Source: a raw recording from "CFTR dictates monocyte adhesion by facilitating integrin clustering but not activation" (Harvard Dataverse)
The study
The authors ask how the chloride channel CFTR, mutated in cystic fibrosis, affects monocyte adhesion and the integrins involved. The flow-chamber recordings cover three experiment days, with or without the chemokine CCL2 and with 0, 10 or 50 µM CFTR inhibitor.

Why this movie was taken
It is one field of the condition without CCL2 (inferred from the folder label) or inhibitor, recorded 2022-09-14. 'Rolling' names the assay, not each cell's behaviour. The monocytes' source is not recorded for this assay; other folders use human blood monocytes. The sheets label the run '5P10I'; the paper describes a chamber coated with P-selectin and ICAM-1. Transmitted light with DIC-like relief, no fluorescence; integrins are not labelled. Dark bands at top or bottom appear to be channel walls. Flow is right to left (inferred); shear stress and time since perfusion began are unknown. 512 x 512 px, about 0.97 µm per pixel (inferred). 200 frames, 0.3 s apart, 0 to 59.7 s; every third raw frame, fixed contrast, no registration or shading correction. Cell density differs between fields.

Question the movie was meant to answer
How do monocytes move on or attach to the coated surface under flow without CCL2 or CFTR inhibitor?

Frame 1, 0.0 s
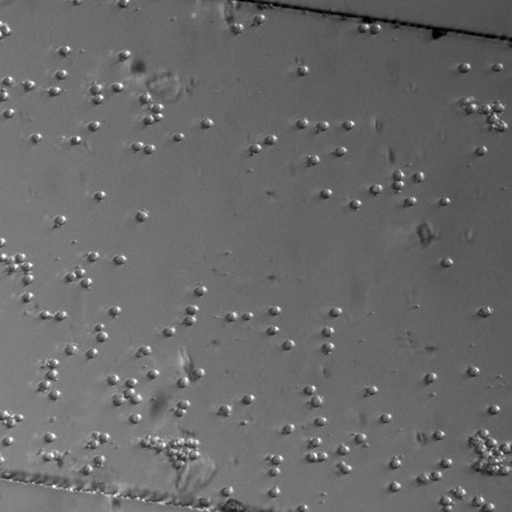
Monocytes leave the bloodstream by being caught on the vessel wall, and this chamber rebuilds that step with two wall proteins. P-selectin normally captures a passing monocyte through PSGL-1, forming bonds that break and re-form quickly enough for the cell to roll. ICAM-1 is the ligand for β2 integrins such as LFA-1 and Mac-1, which hold poorly until signals shift them to a high-affinity state and arrest the cell. CCL2, acting through CCR2, can supply such a signal. Here it is absent and CFTR is uninhibited, so the movie probes how far the cells get without a chemokine. Integrin signals need not be absent, because in neutrophils P-selectin alone activates some β2 integrin through PSGL-1 (PMC9692129).

More than a hundred monocytes already lie at the surface between the channel walls, mostly single or in small groups, with a few dense aggregates. Nearly all are round, about 11 µm across and sharply focused in one plane, with no obvious spreading or polarised shape, as expected of cells that are tethered or recently settled rather than crawling. Small particles clinging to some could be platelets or debris. Aggregates may reflect cell-to-cell capture or clumping before perfusion. One frame cannot separate rolling from firm arrest, since both can involve round cells; their displacement along the flow will decide.

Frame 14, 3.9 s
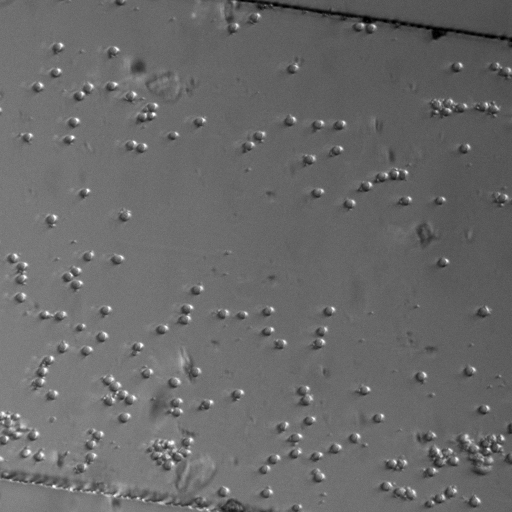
Most monocytes are rolling, not arrested: they creep downstream by roughly 3–11 µm in 3.9 s, about 1–3 µm/s, while fixed marks on the chamber stay put. This slow, shared leftward drift confirms the inferred flow direction and fits P-selectin–PSGL-1 bonds releasing at the rear while new ones form in front, though the cells' rotation is not resolved. Speeds differ between neighbours. A few cells, including a close pair near the downstream edge, barely move; they may hold more selectin bonds or have some active β2 integrin, and a few seconds cannot tell a pause from arrest.

Groups behave less steadily. Upstream clusters rearrange, and four neighbouring cells draw into a string as the trailing ones catch up. Near the lower wall, the large aggregate sheds its downstream tail; a clump then sweeps tens of micrometres within about 0.6 s, far faster than rolling cells. Probably drag on the clump exceeded what its few wall contacts could bear.

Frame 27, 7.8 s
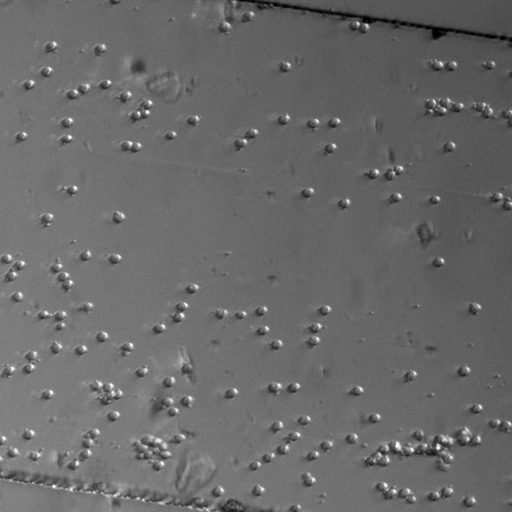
Capture and loss are now visible together: most monocytes keep rolling slowly on reversible bonds, but some contacts fail. Single cells cover about 3–10 µm in 3.9 s. Of the close pair near the downstream edge, the upstream cell has not measurably moved in nearly 8 s and its partner has shifted only 1–2 µm, longer than most bonds could account for singly; many contacts or some β2-integrin binding are possible.

The front cell of the four-cell string breaks away between 5.1 and 6.0 s, apparently lands about 60 µm downstream beside another roller, and both are gone by 7.8 s. Collision or altered local flow may have overloaded their bonds, and no added integrin grip saved them.

Near the lower wall, trailing aggregates move at up to roughly 10 µm/s, run into slower ones and draw out into a chain along the flow. Cells stacked above the surface probably add drag without adding wall bonds, while cell–cell contacts hold the chain together.

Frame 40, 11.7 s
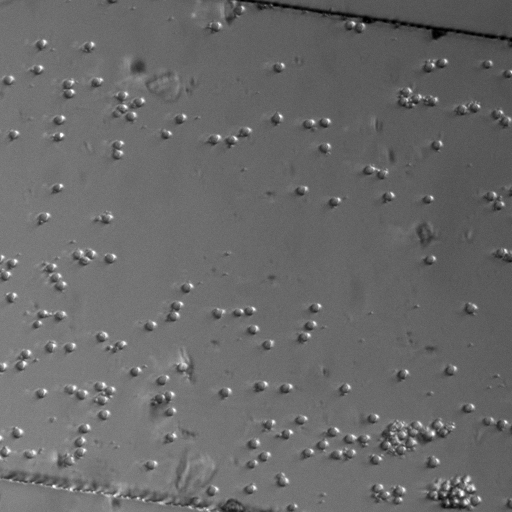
The surface is gaining and losing cells at once, while most monocytes keep rolling at about 1–3 µm/s. New arrivals land beside cells already there: one joins a pair in the mid-upper field by 8.4 s, then rolls at a similar pace. Landing beside neighbours suggests secondary capture, perhaps through L-selectin–PSGL-1, though slower flow around attached cells could do the same.

Clumps show the balance of drag and adhesion. The compact aggregate downstream near the lower wall is gone by 8.4 s. Another, of some tens of cells, enters upstream near that wall by 9.0 s, travels at roughly 40 µm/s, then brakes to about 5 µm/s after 10.5 s and rounds up, presumably as more cells reach P-selectin. The chain sheds its leading cells; its middle slows while the tail catches up and packs in.

Of the downstream pair, the upstream cell has now held for nearly 12 s as a neighbour rolls past, while its partner creeps about 1 µm and a thin beaded strand joins the space between them. A nearby single cell has also stayed put since the start. A minority may therefore have integrin grip without CCL2.

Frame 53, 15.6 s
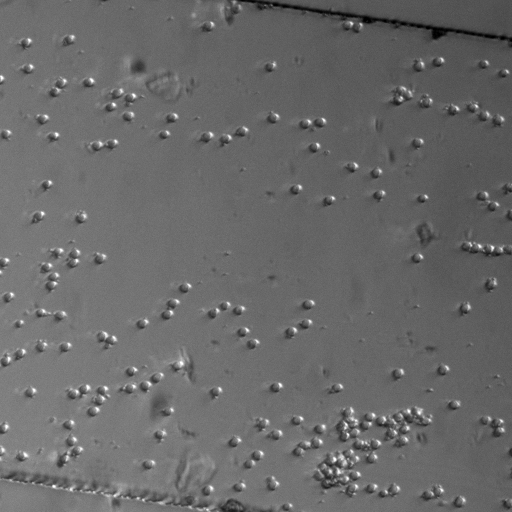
Aggregates near the lower wall show how grip depends on how many cells reach the P-selectin. The upstream part of the elongated clump comes apart at about 12.9 s: cells string into a single-file arc while smaller clusters lag, leaving more cells flat against the wall and slowing the group. The dense aggregate behind it slips about 20 µm near 13.2 s, creeps until 14.1 s, then sweeps roughly 60 µm by 15.0 s, sheds cells, and brakes to about 5 µm/s beside the spread clump. Probably its few wall contacts failed together and new ones, perhaps helped by the neighbouring cells, caught it.

A file of cells entering upstream mid-channel behaves similarly: its leaders arrive at about 20 µm/s, slow to 1–2 µm/s, and followers line up behind. One pair pivots in line with the flow within 0.6 s, as drag swings it about its stronger attachment.

Single cells mostly keep rolling slowly. One cell of the downstream pair has held for nearly 16 s while its partner drifts about 2 µm further away, and the nearby lone cell also holds. This strengthens the case for sustained adhesion, though many selectin bonds could still explain it.

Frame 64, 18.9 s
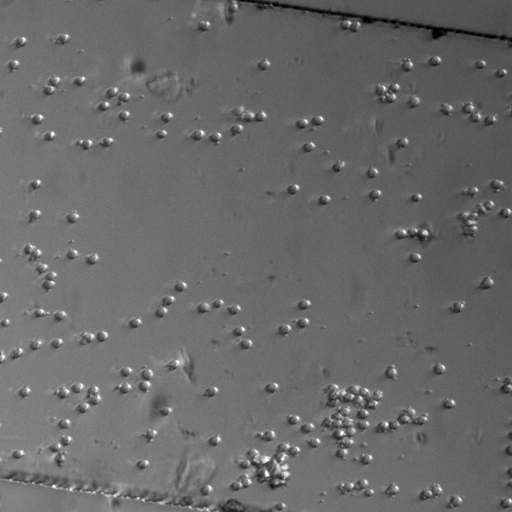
Rolling remains the usual state for single monocytes, at roughly 1–3 µm/s, but one now arrests. Downstream of the spread clump, a cell that had been rolling at about 4–5 µm/s stops against a neighbour by 16.2 s and moves less than 1 µm in the next 2.7 s. Contact or sheltered flow may have slowed it, and P-selectin signals could then have engaged β2 integrin.

The dense aggregate near the lower wall sweeps nearly 30 µm from 16.2 to 16.8 s, almost stops, then jumps again by 18.3 s into slower rollers and slows. Probably its few wall bonds fail together under drag until new contacts catch it. The neighbouring spread clump keeps a front that creeps at about 2 µm/s, while upstream cells swing around or over it and settle in focus as a flatter sheet. Mid-channel, the file of cells bunches up and then breaks forward in steps.

By 18.9 s, new cells appear just downstream of an established roller in the upper field, consistent with secondary capture. In the downstream pair, one cell holds while its partner creeps about 2 µm, trailing a beaded strand upstream. It may be a membrane tether, which load-bears in rolling neutrophils (PMC4928115), or attached particles.

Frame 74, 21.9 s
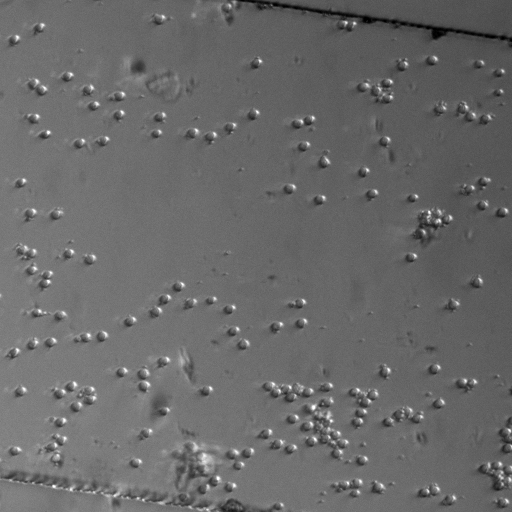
Detachment is now followed by rapid recapture, or not, depending on how well cells can reattach. The dense aggregate near the lower wall slips and creeps until 21.3 s, then moves about 20 µm in 0.6 s and blurs as a body, leaving three sharply focused cells behind. Its wall bonds have probably failed together, and the cell–cell links to those three broke; the blur fits fast slipping or a brief lift from the surface.

The spread clump splits at about 19.5 s. Cells from its upper edge swing downstream, blur, then refocus by 20.4 s as a flat row creeping at ordinary rolling speed. Mid-channel, the file's leaders vanish by 20.4 s, and the cluster behind moves up, packs together and slows. A single cell near the upper wall apparently skips almost 40 µm between 19.8 and 20.4 s, then holds.

The new upper-field arrivals at 18.9 s were gone by 19.5 s, so they were brief contacts or passing cells, not secure secondary capture. A few downstream cells still barely move, including the one that stopped rolling about 5 s earlier.

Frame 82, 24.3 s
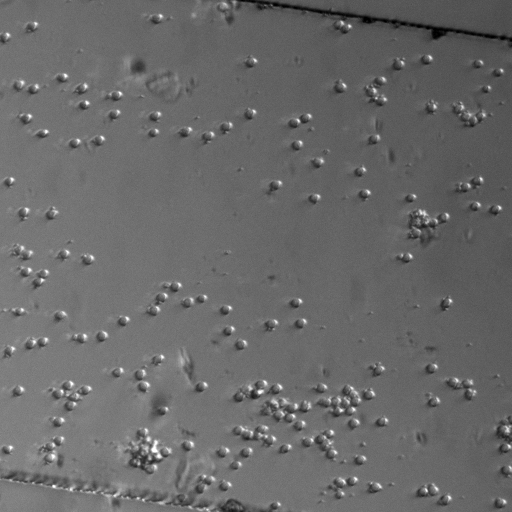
Failed adhesion often ends in recapture here, and being a cluster cuts both ways. The dense aggregate near the lower wall is back in focus by 22.2 s, creeps about 10 µm until 23.4 s, jumps about 25 µm by 24.0 s, then refocuses, leaving a cell behind. P-selectin contacts probably fail together and re-form as it tumbles onto other cells.

The downstream pair separates. The drifting partner's beaded strand, stretched to about 10 µm upstream, disappears at 22.5 s; the cell moves about 13 µm by 23.4 s, and a similar strand then lies ahead of it. This resembles a tether that breaks and swings forward as a sling in rolling neutrophils (PMC4928115), though the strand's nature is unproven. The other cell does not move, so it holds by its own bonds.

In the spread clump, a file packs into a cluster by 22.8 s, then strings out again. Its dense core breaks from the rear cells and advances about 40 µm. A small upstream group blurs at 22.8 s and is gone by 23.1 s, as the cluster just downstream enlarges, consistent with capture by adherent cells.

Most singles still roll at 1–3 µm/s. Three downstream cells do not measurably move, but brief immobility cannot separate selectin bonds from integrin grip.

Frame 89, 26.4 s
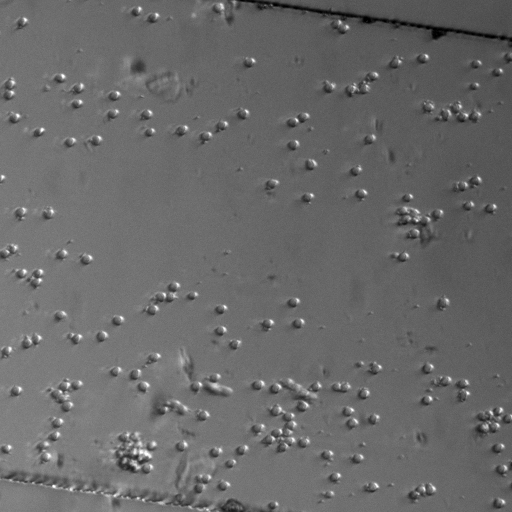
Detachment and recapture now follow each other within a fraction of a second in the spread clump. The four leading cells of its lower file vanish between 24.6 and 24.9 s, and a four-cell row appears about 50 µm downstream beside a slow cell. These are probably the same cells, released together and caught again. The row creeps for over a second, then its leaders blur, lifting or moving fast, while its rear cell stays sharp. The neighbouring dense core smears at 24.9 s and is gone by 25.2 s with no clear recapture. By 26.4 s, two more clusters streak as they slip.

Single cells can slip too: one roller blurs at 25.2 s, skips about 15 µm and lodges among three slow cells, which may brace it or slow the local flow. The cell that left the downstream pair is lost at 24.9 s, while its former neighbour stays in place. Mid-channel, a compact cluster becomes flatter and smaller between 25.2 and 25.8 s. The large aggregate advances only about 15 µm.

Most singles still roll at 1–4 µm/s. A few do not measurably move, so a firmly held minority remains possible without CCL2.

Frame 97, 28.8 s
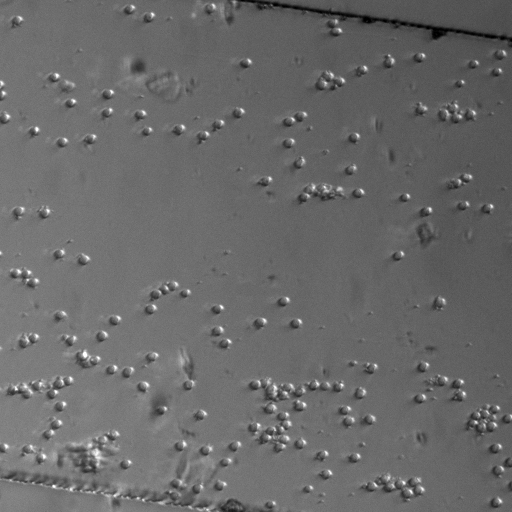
Clusters that lose their grip are mostly caught again, often where cells already adhere. Of the clumps streaking at 26.4 s, the upstream one stops against neighbouring rollers. Another is probably the five-cell group that appears about 55 µm downstream by 27.3 s. That group holds briefly, but by 28.5 s its front cells have piled up and slipped ahead, leaving two cells behind, so bonds to the wall outlasted some cell–cell links. The former leading row is gone from its site, while the group downstream gains cells and then strings into a file.

Mid-channel, the compact cluster blurs as it slides, jumps about 40 µm between 28.5 and 28.8 s, and refocuses as a flatter row between two rollers. Flattening would put more PSGL-1 against P-selectin, and the adherent cells may also brace it. The large aggregate creeps, then smears at 28.8 s as it slips again, leaving cells behind.

Singles mostly roll at 1–3 µm/s. Three downstream cells show no measurable movement, which fits either many selectin bonds or basal integrin grip.

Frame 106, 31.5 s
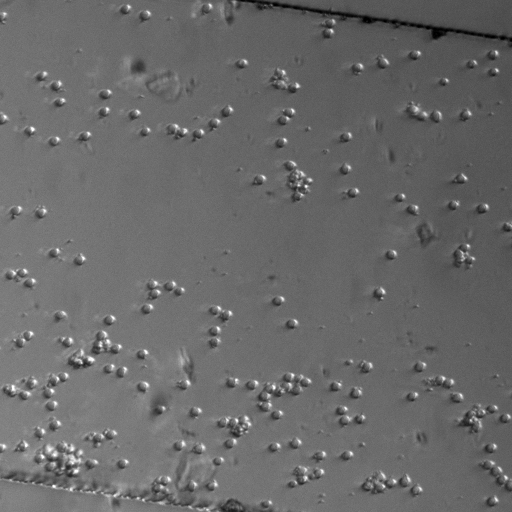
Capture does not require an adherent neighbour. A small cluster appears on bare surface in the upstream half by 29.7 s, advances about 12 µm over 0.9 s, then almost stops. In mid-channel, a lone cell skips roughly 50 µm between 30.6 and 31.2 s and lands with no cell close by. P-selectin on the coating can probably catch both directly.

Neighbours may still help. Cells accumulate beside a slow downstream roller by 30.6 s, just after the front of the spread clump smears and leaves, though I cannot track them individually. An upper-field group jumps about 30 µm between 30.0 and 30.6 s, then slows.

The mid-channel row re-compacted by 29.4 s, so flattening was transient and lasting flat contact cannot explain its slow creep since; rollers at its edge may brace it. The large aggregate refocuses by 29.4 s and continues downstream, separating from a few cells that hold.

Singles mostly roll at 1–3 µm/s. Two downstream cells show no measurable displacement, still compatible with selectin bonds or basal integrin grip.

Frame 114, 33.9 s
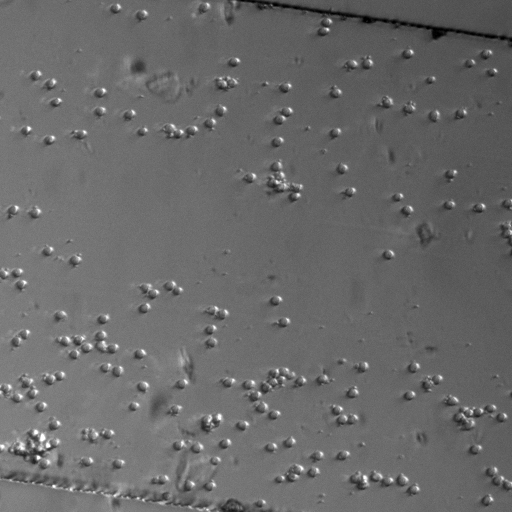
Clusters are unpacking: cells that part from their neighbours keep their own hold on the wall, while masses that stay stacked keep slipping. In the downstream half of the spread clump, one heaped group opens by 33.0 s into a loose single layer that stays in place, probably because more cells touch P-selectin and fewer project into the flow. The cluster just below it smears at 32.7 s and is gone by 33.0 s without clear recapture, leaving one cell rolling, so wall bonds outlasted cell–cell links there.

The upper-field group advances about 50 µm in steps, leaving its rear cell behind. An upstream cluster stretches, then streaks at 33.0 s and leaves; a lone roller nearby also disappears, so single cells are not immune. The large aggregate smears at 32.7 s, refocuses by 33.0 s still heaped, and then slows again.

Most singles still roll at 1–3 µm/s. A few downstream cells, including one lone cell, show no measurable displacement; selectin bonds and basal integrin grip remain indistinguishable.

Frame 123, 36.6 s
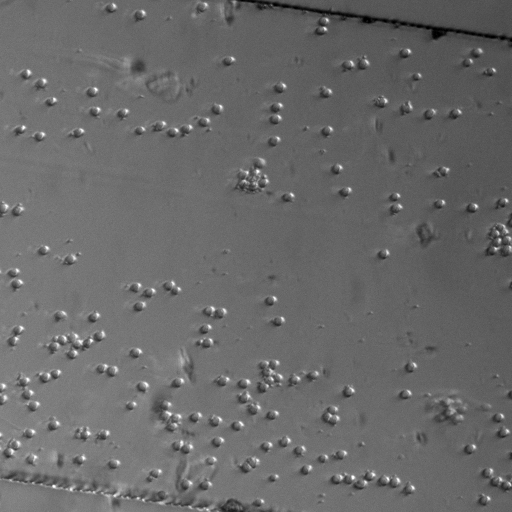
Drag finally carries off the largest aggregate near the lower wall. It creeps until 35.7 s, streaks across the downstream edge at 36.0 s and is gone by 36.6 s, leaving several cells in focus on the wall. Those cells' wall bonds outlasted their links to the mass; any recapture would lie outside the field.

Smaller clumps show both outcomes. Upstream of it, a heaped clump opens from 34.8 s, leaves two cells behind and slides about 40 µm, stopping as an arc against a slow roller. The mid-channel cluster advances nearly 30 µm, taking in the roller ahead of it but dropping a cell at its rear. The upper-field group vanishes between 36.0 and 36.6 s; streaks downstream are probably its cells in flight. Another cluster blurs upstream as it slips.

Singles roll at about 1–3.5 µm/s. Two downstream cells show no measurable displacement while neighbours pass 5–10 µm. A third, which had stayed within about 1 µm for over 30 s, now creeps about 2 µm downstream after other cells crowd against it. A long hold can therefore be reversible, so firm holding remains a minority behaviour of unproven molecular basis.

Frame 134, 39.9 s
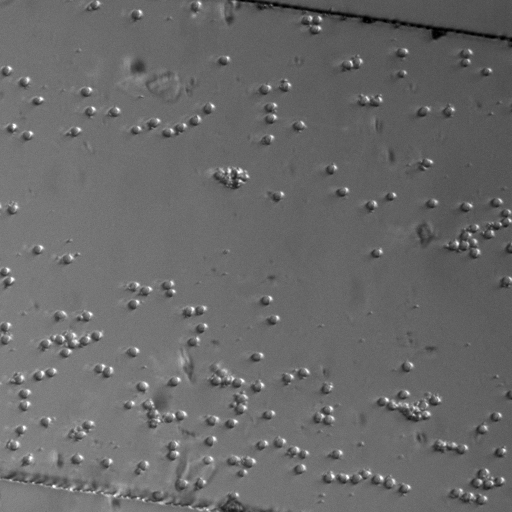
Slipping clumps are regaining the wall, and some then open out. The clump that streaked upstream refocuses by 37.2 s, stays heaped against the roller ahead until 39.3 s, then unfolds by 39.9 s into a looser, elongated group. That may bring more cells onto P-selectin, though earlier openings did not always last. Another compact cluster near the upstream edge pulls out into a ragged file as it advances about 30 µm. The mid-channel cluster lengthens along the flow, then bunches up again by 39.6 s, creeping throughout at about 6 µm/s. In the spread clump, the leading cells jump roughly 25 µm after 39.3 s and leave one cell almost in place, so its wall bonds outlasted its links to them.

In the upper field, a single roller streaks at 39.3 s and probably reappears by 39.9 s about 35 µm downstream, beside another roller. A faster roller also catches a slower one and continues with it as a pair, showing uneven grip among single cells.

Most singles roll at 1–4 µm/s. Two downstream cells still show no measurable displacement, consistent with abundant selectin bonds or integrin grip.

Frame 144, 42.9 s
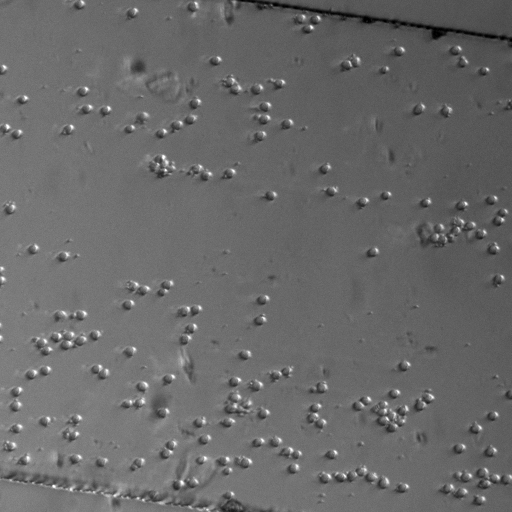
Shear is pulling clumps apart, and what happens next depends on how they land. The mid-channel cluster runs out into a line about 65 µm long by 41.4 s. By 42.0 s its leaders have heaped up again while the rear cells lag as a separate file. Thus cell–cell links hold the front together, while the rear cells probably kept P-selectin contacts of their own.

Near the lower wall, a short upstream file streaks off at 40.8 s. It is probably the row that meets a small slow group about 100 µm downstream by 41.4 s, then slips again to another group by 42.0 s: capture, release and recapture. A heaped cluster there vanishes between 41.4 and 42.0 s, possibly struck by it, with no clear recapture. The spread clump's dense core, in contrast, opens into a looser layer after 41.4 s.

In the upper field, a pair apparently jumps to two rollers by 40.5 s, and a pair then settles ahead of them.

Most singles roll at 1–4 µm/s. Two downstream cells show no measurable displacement, leaving selectin and integrin explanations open.

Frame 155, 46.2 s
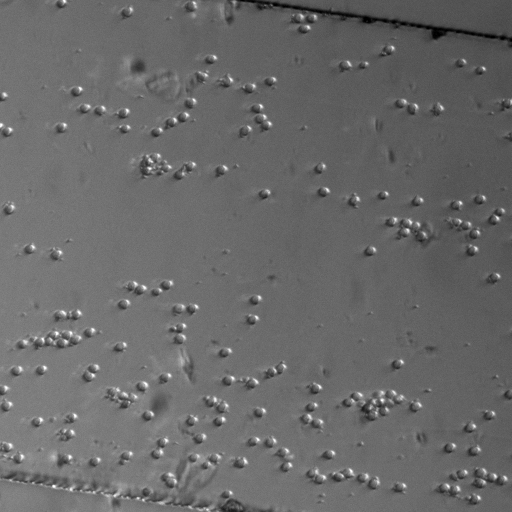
Monocyte clumps keep switching between heaped and spread, and recapture still rescues many that slip. Near the lower wall, a small cluster creeps until 45.6 s. By 46.2 s it has probably jumped about 75 µm and stopped against a few slow rollers, which may brace it while new P-selectin bonds form. The spread clump's dense core, which had loosened, draws together as trailing cells catch up and is heaped again by 46.2 s, so its opening was temporary.

Upstream in mid-channel, another clump splits: its front group advances about 30 µm and flattens, while rear cells keep their own wall contacts. The older mid-channel cluster slows to about 2 µm/s.

Neighbours' grip is uneven. In one downstream pair the trailing cell overtakes its partner, and in a nearby file a cell bunched behind the front slips about 17 µm to lead it after 45.6 s.

Most singles roll at 1–4 µm/s. Three downstream cells show no measurable displacement, one while its adjacent neighbour rolls about 6 µm away; many selectin bonds or basal integrin grip could explain this.

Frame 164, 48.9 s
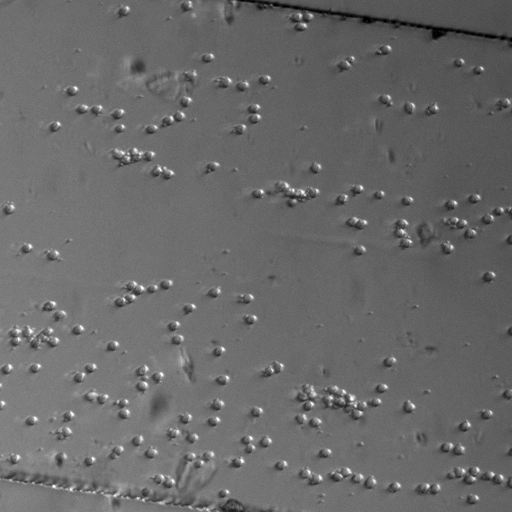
A firmly held monocyte survives a collision. A roller reaches the longest-held downstream cell, swings around it at 47.1 s, rests against it for about a second and goes on ahead by 48.9 s; the held cell moves less than 1 µm. Its adhesion therefore resists a push that often dislodges rolling cells here.

A clump arriving from the flow is braked at the wall but not secured. It blurs over a mid-channel roller at 46.8 s, sharpens by 47.1 s and creeps for about a second, then slips roughly 35 µm between 48.0 and 48.6 s, leaving two cells behind. Its P-selectin bonds were probably too few for the drag on stacked cells. Just upstream, an adherent group splits: two cells jump about 20 µm by 48.0 s and slow, while three keep their own hold.

In the spread clump, the dense core packs up across the flow by 46.8 s. Cells from its upper edge then swing downstream, blurred at 47.4 s, land as a file and heap into a separate front cluster by 48.9 s.

Most singles roll at 1–4 µm/s; four downstream cells show no measurable displacement, two of them recent arrivals at rest after slow rolling.

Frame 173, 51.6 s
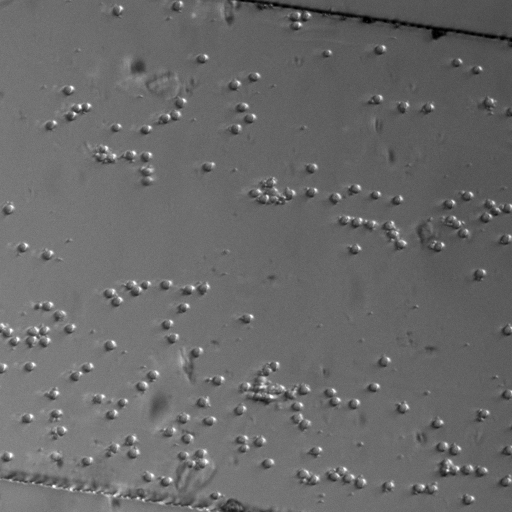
Single rollers lose their grip abruptly but often regain it beside adherent cells. Near the lower wall, a cell streaks at 49.8 s and joins a three-cell group about 30 µm downstream by 50.4 s. In the upper field, a roller probably leaves its place in a streak at 50.7 s and settles with two others by 51.0 s. Midfield, another skips tens of micrometres after 51.0 s and lands against a roller. Contact or slower flow beside adherent cells may let P-selectin bonds re-form.

In the spread clump, the front cluster opens into a file by 49.2 s, but the dense core catches it by 50.4 s. Its front then surges nearly 40 µm, still smeared at 51.6 s, while trailing cells stay behind as separate rollers. The mid-channel clump instead heaps up behind a leader that creeps only about 3 µm.

Most singles roll at 1–4 µm/s. At least three downstream cells show no measurable displacement, still consistent with many selectin bonds or basal integrin grip.

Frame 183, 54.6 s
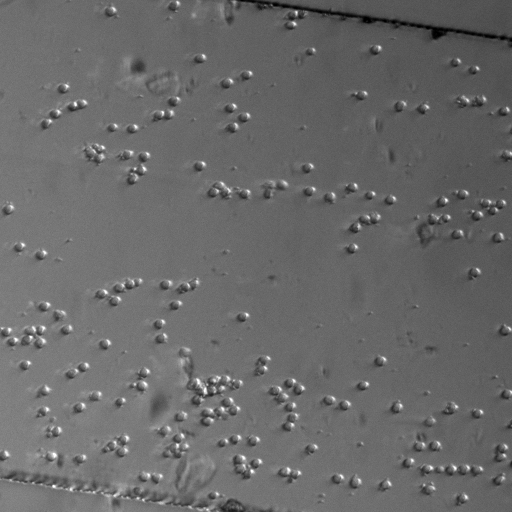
Monocyte clumps regain the wall and open out, but their leaders still outrun or lose their followers. In the spread clump, the dense core that was smeared at 51.6 s is in focus again by 52.5 s. By 53.7 s its front runs ahead while its rear almost holds, drawing the heap into a longer, looser group, probably with more cells on P-selectin. A small group sweeping in as a streak at 53.7 s is caught by 54.0 s, nearly 50 µm downstream, and almost stops beside it; adherent cells may slow local flow or brace newcomers.

Mid-channel, a file's three leaders leave by 52.2 s without clear recapture; the cells behind hold until 53.7 s, then slip about 25 µm. Near the lower wall, an upstream heap unrolls into a single file by 53.1 s.

Most singles roll at 1–3 µm/s, and four downstream cells remain stationary. The longest-held one no longer looks like the round rollers: its surface relief has fallen by about 15% since the start and its outline is less smooth, whereas rolling cells have not changed consistently. It is probably beginning to flatten onto the coating, which favours integrin-mediated adhesion over selectin bonds alone, although integrins are not labelled.

